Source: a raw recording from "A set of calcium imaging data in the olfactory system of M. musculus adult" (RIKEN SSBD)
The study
In vivo two-photon GCaMP imaging of the adult mouse olfactory system (sensory neuron cell bodies, their axon terminals in glomeruli, and mitral/tufted cells). The collection was made to compare activity during nasal airflow (natural breathing, artificial sniffing or continuous flow) and during odors at several dilutions.

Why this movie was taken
It is one odor trial of many, in a living, tracheotomized mouse. GCaMP3 (brighter when calcium rises) reports mitral/tufted cells; the signal is inferred to be their dendrites in glomeruli. Benzaldehyde 1:100 (from the file name); artificial sniffing, one cycle per 0.6 s (inferred). Odor time is not recorded; onset near 55 s is inferred from signal timing in sampled trials of this series, and the end is unknown. Both panels show the same 509 x 509 µm field. Left: fluorescence. Right: dF/F against the mean of 48-53 s: black no change, red to yellow to white increase, blue to cyan decrease. 88 frames, 0.429 s apart, 39.9-77.3 s of an 81 s recording. Frames are a 3-frame running mean, so onsets are blurred; single sniffs are not resolved and flicker may be aliasing. No motion or bleaching correction.

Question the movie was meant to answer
Does fluorescence change in this field around the odor period, and if so where, when and in which direction?

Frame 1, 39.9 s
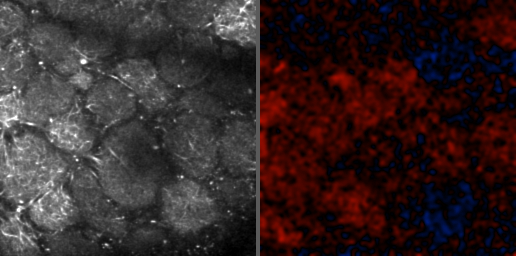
The dorsal olfactory bulb is shown in its glomerular layer, where round territories roughly 100 µm across are separated by darker gaps. In mice generally, sensory axons carrying one receptor type converge on a glomerulus and release glutamate onto the apical dendrites of its mitral and tufted cells, while periglomerular and short-axon cells inhibit the axon terminals and dendrites. Depolarization and firing let calcium into these dendrites, and GCaMP3 brightens. The fine mesh inside the glomeruli and the bright strands running between some of them are probably dendritic tufts and processes of labelled cells; uneven brightness reflects expression and depth as well as resting calcium.

Benzaldehyde will test which glomerular channels are excited, which are suppressed, and when. Artificial sniffing already drives air over the epithelium, so the baseline need not be silent.

The bulb is now about 15 s before the inferred odor onset. Calcium signal is slightly above the later reference across many glomeruli, but slightly below it in two whole glomeruli, one dim and one brighter. Because these differences follow glomerular borders, the channels probably fluctuate partly independently, through airflow-driven input or local inhibition. Bleaching or slow drift could contribute to the broad elevation, so none of this is an odor response.

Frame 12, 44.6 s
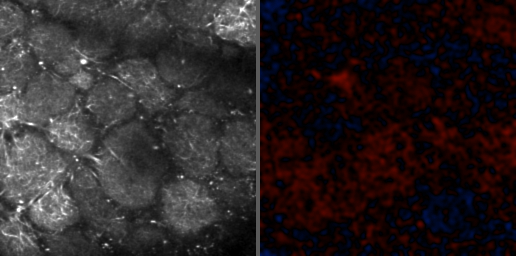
The mitral/tufted dendrites are still in their pre-odor state: glomerular calcium wanders around baseline and no channel shows a sustained response. The broad elevation noted earlier has largely faded, but unevenly and with reversals. The large central glomerulus dips below reference near 42.5-43 s and is slightly above it about a second later, while glomeruli to its left dip as it recovers and then rise again. Bleaching alone cannot produce such reversals. Fluctuating airflow-driven input and local inhibition are probable sources, although aliased sniff rhythm or small tissue movements could contribute.

The dim glomerulus that began below reference has returned close to it; the brighter one keeps crossing back and forth, so neither is good evidence of lasting suppression. One small glomerulus beside the brightest spot is repeatedly elevated and still is, perhaps because its tufts have stronger ongoing input, though a slight focus shift could mimic this. These modest swings are the background any benzaldehyde response must exceed.

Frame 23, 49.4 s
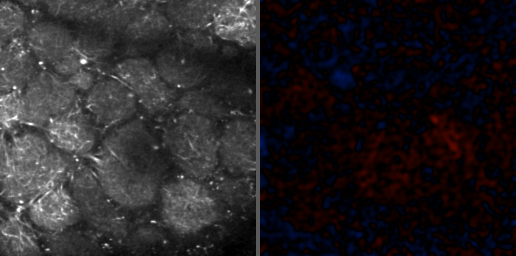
The mitral/tufted dendrites are still in their pre-odor state, and part of their activity is paced by airflow. Since the clip began, whole glomeruli, most clearly the upper-right corner one, the bright lower-right one and the elongated one above the centre, wax and wane by about 2-3% every 1.5 s, as a 0.6 s sniff would appear at this scan rate; averaging hides the larger true swing. Even without odor, mouse sensory and mitral/tufted cells lock to the sniff, probably partly through mechanosensation [PMC7378796].

Other events are irregular. In the glomerulus just right of the large central one, calcium flickers rather than staying raised: about 7% up at 46.8, 47.6 and 48.5 s, but at reference at 48.1 s. Its whole tuft takes part, so its cells were probably driven together. A left-hand glomerulus and the small one beside the brightest spot rise together around 47.6 s, then relax within a second; the small one is now below reference, so its earlier elevation was fluctuation.

An elongated spot of about 11 by 23 µm appears at full strength for a single scan near 46.8 s and leaves no tail. GCaMP3 would decay more slowly, so something bright passing through is likelier than a calcium transient.

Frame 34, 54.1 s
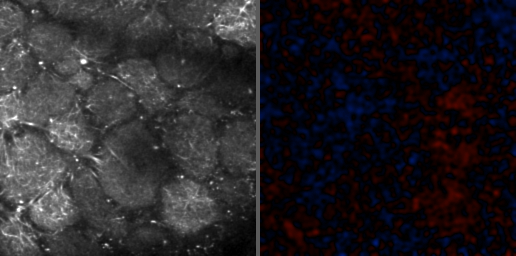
The mitral/tufted dendrites are still at baseline, and no channel has yet exceeded its spontaneous range. The glomerulus just right of the large central one loses its earlier elevation by about 50.2 s, lies below reference at 51.1 s, and is modestly raised again at 53.2-54.1 s. The large central glomerulus also dips at 51.1 s, but is only weakly and patchily raised at 53.2 s. Probably its ongoing airflow-driven excitation and local inhibition wax and wane. The dip need not be active suppression: these seconds supply the reference, so an early elevation makes the later return look negative.

The elongated glomerulus above the centre rises near 53.2 s and has relaxed by 54.1 s. Now the right-hand glomerulus, the dim one above it and the bright one below it are slightly raised together, perhaps through shared input, though slight tissue movement could contribute. This grouping is worth following, but it is no larger than earlier swings and precedes the inferred odor onset, so it is not yet a benzaldehyde response.

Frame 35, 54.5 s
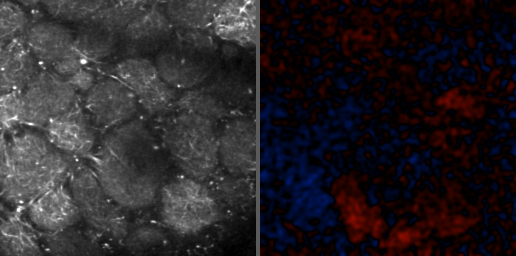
Benzaldehyde has probably begun to reach the epithelium: mitral/tufted dendrites in a few glomeruli are gaining calcium together, close to the inferred onset. The largest rise, about 12%, is in the dim glomerulus below the large central one; the dim, wedge-shaped one between the large central and bright lower-left glomeruli gains about 7%. Both were near reference 0.4 s ago, so their sensory axons are probably now releasing more glutamate. Frame averaging can pull the apparent onset earlier by about one frame.

Meanwhile calcium falls modestly below reference, by about 4-6%, in the bright lower-left and large left glomeruli. Periglomerular and short-axon inhibition recruited by the active channels could do this, but both channels also swing with the sniff before odor, so a sniff-linked or spontaneous dip is at least as likely. The sharp border between rise and fall argues against uniform drift.

The dim glomerulus above the right-hand one stays raised, with a change too small to separate from its earlier fluctuation, and the right-hand and bright lower-right ones have hardly changed. That weak group still says nothing about odor; persistence must confirm the response.

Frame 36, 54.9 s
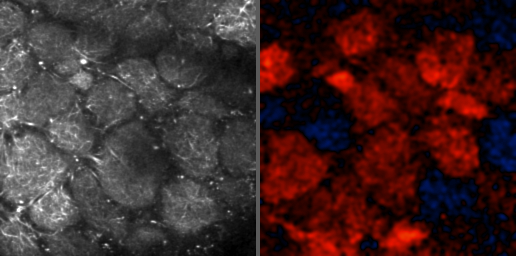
Benzaldehyde has probably now reached much of the sensory epithelium: within about 0.4 s the mitral/tufted dendrites of many glomeruli gain calcium, a broader and stronger rise than any earlier fluctuation. The strongest gains, about 30%, are in the one beneath the large central glomerulus, which was already leading, and the small one beside the brightest spot, followed by one at the left edge, the lower-left margin and the dim elongated one below the upper-right glomerulus, at 20% or more. The upper-right, right-hand, large left and large central glomeruli rise more moderately. A concentrated odor probably binds many receptor types with different affinities, so their axons release glutamate in graded amounts.

A few whole glomeruli stay or fall slightly below reference, including the bright one upper-left of the large central glomerulus, the bright lower-right one and one at the right edge. Lateral inhibition is possible, but these dips are within the spontaneous range. Their sharp borders argue against uniform tissue movement.

The bright lower-left glomerulus has recovered, so its earlier dip was not lasting suppression. The wedge-shaped one has not weakened but stays near 10% and is being overtaken, so leading the response does not mean being driven most strongly.

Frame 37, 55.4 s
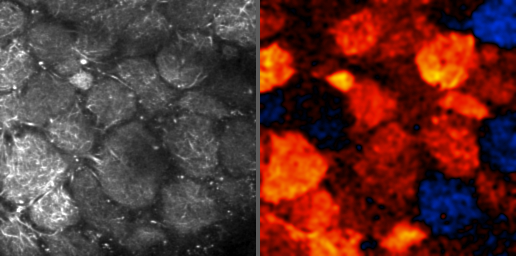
The odor response is now separating the glomerular channels: excited dendrites gain more calcium while a few others lose it. The small glomerulus beside the brightest spot climbs most, from about 31% to 67%, and the one beneath the large central glomerulus reaches about 56%. The large left, upper-right, lower-left margin and left-edge glomeruli each gain a further 25-30% across the whole tuft, and the bright lower-left one joins them. Sensory axons tuned to benzaldehyde are probably releasing glutamate with each sniff, and calcium is building up; frame averaging stretches this rise slightly. The large central glomerulus gains little, and the wedge beside it stays weak, so the early rise did not predict strong drive in every channel.

Calcium falls further below reference in the upper-right corner glomerulus, to about -15%, and in the lower-right one, to about -9%, and stays low at the right edge. Their ongoing, sniff-paced activity is probably being cut, either by interglomerular inhibition or because their sensory input is weaker. The glomerulus upper-left of the large central one remains only slightly low, within its baseline range, so suppression there is undecided.

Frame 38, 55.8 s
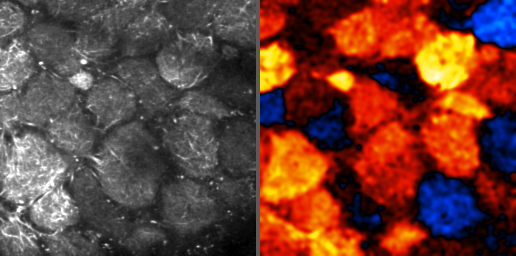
Benzaldehyde is now driving some channels much harder than others. Mitral/tufted dendrites in the upper-right glomerulus make the largest gain, from about 44% to 83%, and their strands visibly brighten in the fluorescence; the small one beside the brightest spot is still the highest, near 96%. In the upper-right tuft the lower-left side is strongest, perhaps because dendrite density or input is uneven. The left-edge glomerulus and the elongated one below the upper-right glomerulus gain about 25%, while the large left, right-hand, bright lower-left and large central ones gain about 10-17%. Sustained glutamate release with calcium building over sniffs probably explains this. The one beneath the large central glomerulus, which led the response, has stopped rising, so the channels differ in time course too.

Calcium falls further in the upper-right corner and lower-right glomeruli, to about -27% and -15%, beyond any pre-odor swing, so these are now clearly suppressed, through interglomerular inhibition or loss of sensory drive. The elongated glomerulus above the centre switches from about 10% up to at or below reference, despite active neighbours. The glomerulus upper-left of the large central one remains only slightly low.

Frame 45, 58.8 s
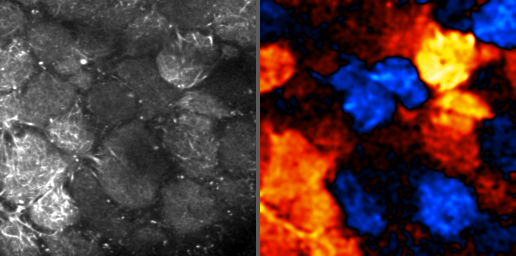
The benzaldehyde response is sorting into sustained, transient and biphasic channels. Mitral/tufted dendrites in the upper-right glomerulus peak near 56.7-57.1 s and stay strongly active, as do the elongated one below it and the large left and bright lower-left glomeruli, so odor drive probably continues there. The large central glomerulus and the early leader beneath it fade to reference, and the left-edge one loses more than half of its peak.

The small glomerulus beside the brightest spot loses its strong excitation from 56.7 s and is below reference by 58.4 s. The round one directly above the large central glomerulus crosses from raised to clearly lowered at about 57 s, while the elongated one beside it falls earlier and deeper. Adaptation of sensory neurons or presynaptic inhibition could end excitation; falling below baseline suggests that ongoing, airflow-driven activity is also cut, by local inhibition or by reduced sensory input. Steady neighbours argue against a focus shift.

The early-rising wedge is now suppressed, like the upper-right corner and lower-right glomeruli. The glomerulus upper-left of the large central one moves above reference, by about 12%, so its dip was not lasting suppression.

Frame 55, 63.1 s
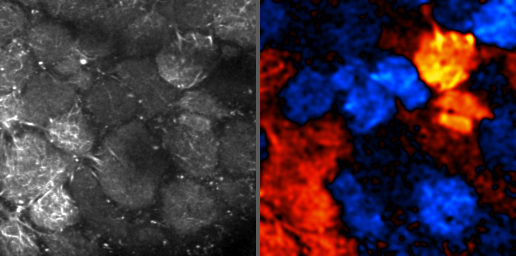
The benzaldehyde response is weakening but keeps its map: excitation declines gradually while suppression holds. Over these seconds, calcium in the mitral/tufted dendrites of the upper-right glomerulus, the elongated one below it and the bright lower-left one falls by about a third; the large left and left-edge ones lose more than half, and the right-hand one drops to about 10%. Sensory adaptation, presynaptic inhibition or the odor's unrecorded end could reduce drive; bleaching may add to the broad decline. The excited channels still flicker with the sniff, so inhaled odor probably still drives them. The lower-right glomerulus and the elongated one above the centre, sniff-paced before odor, have lost that flicker. Their suppression is therefore a loss of airflow-driven activity, through local inhibition or reduced sensory input.

Suppression also spreads to the dim round glomerulus just above the bright one upper-left of the large central glomerulus, which drops below reference by 59.7 s and deepens through about 61 s. That bright neighbour instead gains calcium gradually, a weak, late excitation, perhaps through release from inhibition.

Thin processes appear in several glomeruli around 61-62.3 s while the tissue shifts by a fraction of a micrometre; this explains them better than simultaneous single-dendrite activity.

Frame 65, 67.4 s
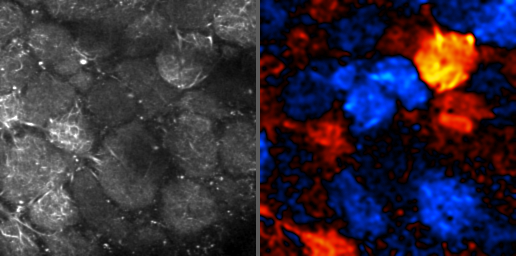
Benzaldehyde drive is now being withdrawn from a whole set of channels within about a second. Calcium in the mitral/tufted dendrites of the large left and bright lower-left glomeruli declines slowly until 66.6 s, then collapses nearly to reference by 67.4 s. The elongated glomerulus below the upper-right one halves in the last 0.4 s, from about 34% to 18%, and the right-hand one falls too. Frame averaging may be softening an even sharper, nearly simultaneous fall. This probably reflects loss of sensory glutamate input, perhaps at odor offset, though abrupt inhibition is possible. The earlier gradual decline therefore looks more like adaptation or bleaching than odor removal.

Other channels gain calcium as these fall. The upper-right glomerulus, which had levelled off near 54%, edges up to about 60%; the bright one upper-left of the large central one and the lower-left margin gain about 8-10%. Release from inhibition could lift them, or a response to the falling concentration. Suppression persists above the large central glomerulus and at lower right, so it has not lifted with the first loss of excitation, while the upper-right corner glomerulus has eased slightly. These opposing changes argue against uniform focus drift.

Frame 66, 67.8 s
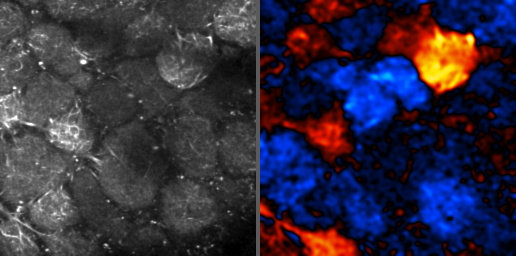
The mitral/tufted dendrites that benzaldehyde excited are now shutting off and, in the large left glomerulus, overshooting below baseline. Calcium there passes from near reference to about -14% across the whole tuft in 0.4 s, and the bright lower-left glomerulus dips slightly below. The elongated glomerulus below the upper-right one collapses to about reference, only about a frame behind the left ones. Odor offset remains the likely cause; afterhyperpolarization or lingering inhibition could produce the undershoot. Bleaching may lower the final level, but not this abruptly.

At the same moment several channels gain calcium: the upper-right glomerulus climbs to about 65%, the lower-left margin to about 42%, the bright one upper-left of the large central one to about 27%, and a dim upper-left glomerulus to about 12%. This looks like an off response, perhaps rebound as inhibition is released. Elsewhere a subset of mouse mitral/tufted cells responds selectively to falling odor concentration [PMC6397952].

Suppression lifts substantially in the upper-right corner glomerulus, from about -21% to -12%, perhaps as inhibition wanes or its airflow-driven input returns, but holds at lower right and directly above the large central glomerulus.

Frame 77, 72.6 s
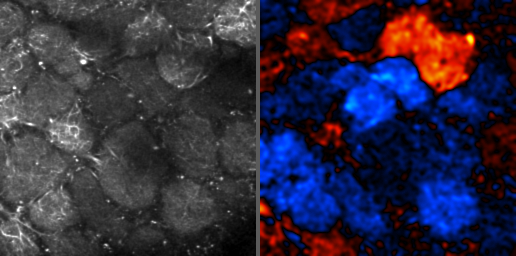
Benzaldehyde excitation keeps draining away, but the circuit has not returned to baseline: one channel turns on strongly for a second time and suppression persists. In the upper-right glomerulus, mitral/tufted calcium falls from its offset peak near 65% until about 71 s, then nearly levels off at about 36%, so slow firing decay or residual odor probably adds to GCaMP clearance. Its upper-left neighbour, transiently excited near 56 s and back at reference by 63 s, climbs from about 10% to 35% over 4 s and holds, its strands brightening. Coming after the probable odor offset, this may be an off response through disinhibition, or delayed drive as odor concentration falls. Opposite changes in these neighbours argue against simple drift.

The upper-right corner glomerulus is back at reference by about 70 s. The bright glomerulus upper-left of the large central one loses about half its offset gain and stays weakly, patchily raised; the right-edge one becomes slightly raised. The bright lower-left glomerulus and the elongated one below the upper-right one sink to about -15%, joining the large left one, while suppression holds above the large central glomerulus and at lower right. Lasting inhibition or reduced sensory input could explain this, with some bleaching.

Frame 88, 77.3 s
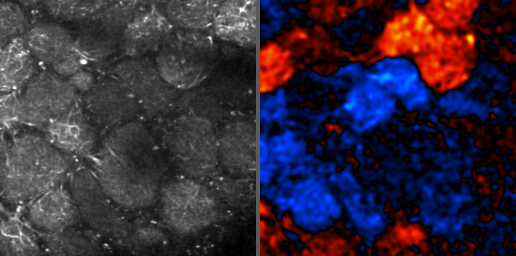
The mitral/tufted network is still reorganizing about 10 s after the probable benzaldehyde offset, as more channels turn on late. Calcium climbs from about 10% to 32% in the left-edge glomerulus, whose tuft brightens, and from reference to more than 20% in the dim one beneath the large central glomerulus; both were strongly excited at odor onset. The glomerulus at the top, above the upper-right one, climbs to a similar level from about 73.4 s although the odor never excited it. The first two could be sensory neurons recovering from adaptation or depolarization block as residual odor falls, and they flicker with the sniff, as renewed inhaled drive would. The top one shows little flicker and better fits rebound from inhibition or a preference for low concentration. Bleaching cannot brighten these tufts.

Suppression lifts gradually in the lower-right glomerulus from about 73.4 s, leaving it only slightly low, and in the small one beside the brightest spot, whereas the pair above the large central glomerulus barely recovers. Inhibition or reduced input therefore probably ends separately in each channel. The upper-right glomerulus fades slowly and its upper-left neighbour stays near 40%, while the right-edge one fades by 77.3 s. Recovery is incomplete when the clip ends.

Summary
In each glomerulus, sensory axons, generally of one receptor type, excite mitral/tufted dendrites, while local interneurons can inhibit both. GCaMP3 therefore reports each channel's net activity. Before odor (39.9-54.1 s), calcium wandered modestly, and several glomeruli were paced by the artificial sniff. At 54.5-54.9 s many glomeruli gained calcium. By 55.8 s they differed strongly: the upper-right, left-edge and large left ones were excited, while the upper-right corner and lower-right ones were suppressed.

From 57 to 63 s, some channels switched from excitation to suppression, and others declined slowly, probably through adaptation and inhibition. At 66.6-67.8 s excitation collapsed almost together in the left glomeruli and the elongated right-hand one, which suggests odor offset. At that moment the upper-right glomerulus and a few others rose briefly. From about 68 s its upper-left neighbour, and after about 73 s other glomeruli, became active late, while the pair above the large central one remained suppressed. The network had not returned to baseline by 77.3 s.

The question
Yes, fluorescence changes in both directions, in patterns that follow glomerular borders. The movie answers where, when and in which direction clearly, but the cause only partly. The frame at 54.1 s shows only baseline fluctuation; 55.8 s shows widespread excitation beside clear suppression. By 67.4 s many responses have ended, while the upper-right glomerulus remains excited and the central pair suppressed; 77.3 s shows late excitation and lasting suppression.

Two further benzaldehyde trials of the same field repeat the onset near 55 s, the collapse near 67 s and most signs and late rises, so the pattern is locked to the trial rather than spontaneous. Without a blank-air control or recorded odor times, they cannot separate benzaldehyde from other effects of delivery. Bleaching may add to late, weak decreases, but cannot explain the abrupt, opposite changes in neighbouring glomeruli.

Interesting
1. Some channels respond twice. The left-edge glomerulus, the one beneath the large central one and the upper-left neighbour of the upper-right one are raised at onset, near reference by about 66 s and raised again at 77.3 s; the top one rises only late. The late rises recur in all three trials. I am confident of the pattern, not its cause: the first two flicker with the sniff late on, which favours recovering sensory drive, while the others hardly do, which favours rebound. Image axon terminals and mitral/tufted dendrites together across dilutions and odor durations.

2. Suppression erases airflow-driven activity. The lower-right glomerulus and the elongated one above the centre swing with the sniff before odor by about 2-3% and by only 0.1-0.3% during it, in all three trials, while the upper-right glomerulus and the one below it swing more. I am fairly sure, though sniffs are seen only through aliasing. Inhibition or lost sensory input could do it; fast glutamate imaging with local GABA-receptor block would tell. The round glomerulus is less dependable: its suppression is nearly absent in the repeat where its excitation was strongest.

3. The upper-right glomerulus outlasts the collapse near 67 s and first rises briefly, in all three trials. Its receptor may bind residual odor tightly, its cells may keep firing, or release from inhibition may lift it. The pattern is clear, the mechanism is a guess. Measure odor with a photoionization detector, and compare terminal calcium with mitral/tufted spiking.

